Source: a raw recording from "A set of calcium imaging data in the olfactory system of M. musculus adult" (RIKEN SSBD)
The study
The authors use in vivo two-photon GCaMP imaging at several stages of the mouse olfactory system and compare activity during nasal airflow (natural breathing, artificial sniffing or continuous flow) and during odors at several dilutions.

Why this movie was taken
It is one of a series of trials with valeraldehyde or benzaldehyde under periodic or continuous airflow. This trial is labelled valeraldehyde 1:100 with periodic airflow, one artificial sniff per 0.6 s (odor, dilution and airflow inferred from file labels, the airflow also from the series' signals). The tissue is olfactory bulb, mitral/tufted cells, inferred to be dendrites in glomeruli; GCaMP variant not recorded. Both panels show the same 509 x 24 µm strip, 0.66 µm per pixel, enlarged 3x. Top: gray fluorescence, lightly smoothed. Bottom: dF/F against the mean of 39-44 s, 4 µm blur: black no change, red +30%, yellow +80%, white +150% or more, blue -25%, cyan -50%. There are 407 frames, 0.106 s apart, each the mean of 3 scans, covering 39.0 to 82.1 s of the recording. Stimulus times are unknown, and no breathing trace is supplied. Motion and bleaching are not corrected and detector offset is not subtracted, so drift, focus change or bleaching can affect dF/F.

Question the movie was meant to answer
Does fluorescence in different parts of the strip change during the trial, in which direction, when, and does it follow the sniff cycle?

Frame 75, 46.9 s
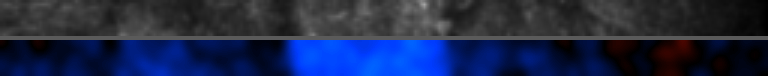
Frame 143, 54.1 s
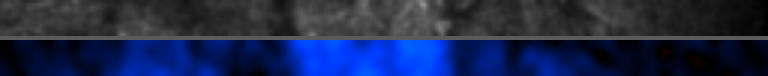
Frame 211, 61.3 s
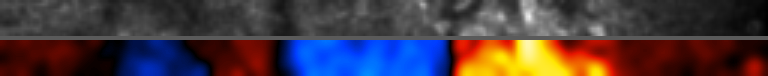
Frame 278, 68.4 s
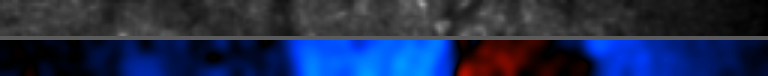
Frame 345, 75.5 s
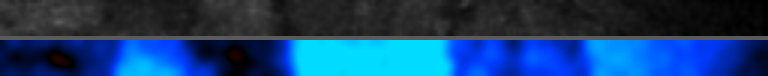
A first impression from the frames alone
Odor offset briefly silences the airflow response of a glomerulus that the odor excited only modestly. Seen: the crest due near 61.5 s is missing. The center falls to about 45% below its mean at 61.8 and 62.4 s, close to the floor it later reaches without pulses, and crests return to near the mean by about 65 s. Its odor-period crests were raised mainly for the first two sniffs, so strong odor-driven calcium is an unlikely cause of the later silence. Inference: lateral inhibition from strongly driven neighbors, adaptation of its own sensory neurons to odor plus airflow, or a change in the airflow pulse when the odor valve closes. Small ripples elsewhere suggest that airflow did not stop for the whole 3 s, but one altered pulse remains possible.

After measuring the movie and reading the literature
Smell's end briefly mutes a glomerulus's airflow response
For a few seconds after one odor stops, a smell-processing unit in a mouse's brain responds less to puffs of clean air, and a matching dip under steady airflow suggests that this is partly true suppression, although the first puff itself may have been weak.

Not testable here: nasal pressure, a blank-valve trial, sensory-axon calcium and a second valeraldehyde periodic trial. One test that was run came out partly against the claim: the first pulse after odor is below normal in 6 of 6 regions.

What is seen, in one glomerulus in one trial, is clear. Each artificial sniff evokes a calcium crest; valeraldehyde raises crests only from 1.24 to 1.33 of the early mean. When it ends, one crest is absent and the following pulses are 0.31, 0.62, 0.63 and 0.78 of normal, with a no-pulse null of 0.02. Calcium decays with a time constant of 0.12 s, so a normal crest could not hide. The signal nears the no-airflow floor without passing it: airflow drive is lost, and inhibition below rest is not shown. Averaging three scans per frame, drift and saturation cannot produce this.

The missing first crest may be partly delivery. Two left regions keep about half a pulse at best, and in 2 of 2 benzaldehyde periodic trials two left regions skip exactly one pulse. Yet a right-hand region there skips none in 2 of 2, so a complete airflow gap is unlikely.

A weak first pulse does not explain what follows. By 62.7 s the second left glomerulus is back to 1.17 and the right neighbor is at 2.5 times its pre-odor pulse, while the center is at 0.62. In the single valeraldehyde trial with continuous airflow, the corresponding area (local registration 0.77) falls to 0.63-0.68 and is half recovered at 63.9 s, against 63.3 s here, while a left region stays flat. After benzaldehyde in continuous flow it barely dips (0.93-0.97), and in periodic benzaldehyde its later pulses are enhanced in 2 of 2. The suppression is therefore odor-dependent; excitation of the glomerulus alone does not predict it.

The reader ruled out the glomerulus's own strong drive because excitation looked modest. That does not hold: under continuous flow valeraldehyde more than doubles the signal of the matching area. Odor and airflow share a pathway in receptor neurons, and adaptation there is my leading, untested mechanism (45%); lateral inhibition follows (30%). Against adaptation, benzaldehyde also excites the center without a lasting dip; against lateral inhibition, the same neighbor driven threefold by benzaldehyde leaves the center unsuppressed.

The nearest paper opened reports minutes-long habituation of glomerular odor responses. What may be new is a seconds-long loss of the clean-airflow response in some glomeruli. The far-right region is depressed longer, so it is not unique to the center. The probable source, Iwata et al. 2017, was unreadable and may plot these trials.

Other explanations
1. Missing or weak first airflow pulse at odor closure: about 45% as a contributor to the first crest, about 12% as the whole explanation. For: first pulse low in 6 of 6 regions in the main movie; in benzaldehyde periodic trials, L5-100 (0.04, 0.12) and L130-175 (-0.00, -0.10) skip exactly one pulse in 2 of 2, then L130-175 is back at 2.2-2.7x. Against: R475-575 skips none in 2 of 2 benzaldehyde trials (1.76, 4.6x at 61.27 s), L125-180 keeps 0.45 in the main movie (residual odor could supply it), and several sniffs of graded recovery plus the continuous-flow dip are unexplained.
2. Lateral inhibition from driven neighbors: about 30%. For: suppression varies by glomerulus, R460-740 is driven 2-4x. Against: with benzaldehyde in continuous flow R460-560 is driven 3.0-3.4x and the center only reaches 0.93-0.97, then rises to about 1.3; the inhibiting set may differ because R590-740 was itself inhibited.
3. Flow reduced for seconds: about 8%. Against: L125-180 and R460-560 have full or enhanced pulses by 62.7 s; L0-100 flat in continuous flow.
4. Focus, drift, bleaching, blood flow: <3%. Against: shifts tiny, reversible, bounded by the glomerulus, pulse size itself changes.

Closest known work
Nearest, PMC4585128 (opened by passages): glomerular odor responses stay reduced for minutes after 30 s of odor, attributed to peripheral input. Same: post-odor loss of response. Left as new: a seconds-long loss of the clean-airflow response, after about 6 s of odor, differing between glomeruli.
PMC7198493 (opened by passages): odor and mechanical stimuli share a cAMP pathway in receptor neurons; OMP-knockout neurons fall silent. Same: candidate mechanism. Differs: no odor-then-airflow test in vivo.
PMC3578271 (opened by passages): offset and inhibited responses of juxtaglomerular neurons. Differs: other cells, no airflow response.
PMC6397952 (opened by passages): M/T spiking signals concentration decrements per sniff. Differs: no suppressed clean-air response in the passages read.
PMC3027679 (opened by passages): airflow alone entrains rat M/T cells. Differs: no post-odor suppression in the passages read.
PMC7378796 (opened by passages): sniff-locking of OSN and M/T signals; no offset suppression in the passages read.
PMC7335155 (opened by passages): odor antagonism in OSNs; not offset.
PMC11521970 (abstract only): odor-evoked potassium current; possible mechanism.

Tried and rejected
- My first claim that two regions had a full pulse at 61.44 s (1.53x, 1.29x): withdrawn. Maximum minus median also scored falling odor signals (R460-515 8.0x). With local rise and a no-pulse null, they are 0.50 (marginal) and 0.45.
- Recovery to 1.00 at 65.04 s: revised to 0.73-0.82 at about 65.1 s.
- Slow calcium decay hiding a crest: center tau 0.122 s at airflow end; a normal crest would show.
- Fall below the resting floor: not seen (0.40 against 0.28).
- More odor drive, more suppression: no such relation across columns (rho 0.26, p=0.07). The relation with airflow dependence (rho -0.79) is partly built in and is not used as support.
- Averaging and excerpting: each frame averages 3 scans (0.106 s against a 0.6 s cycle), which cannot erase a crest; the continuous 39-82 s excerpt includes pre-odor and no-airflow periods. Narrow strip: one plane, cannot see other neighbors. The lack of motion correction is harmless at <=0.7 px.
- Drift, saturation, bleaching: too small.
- Benzaldehyde periodic movies as same-site replicates: left and center parts register 0.57-0.71, the right part 0.13-0.18, so regions are compared only within each movie.

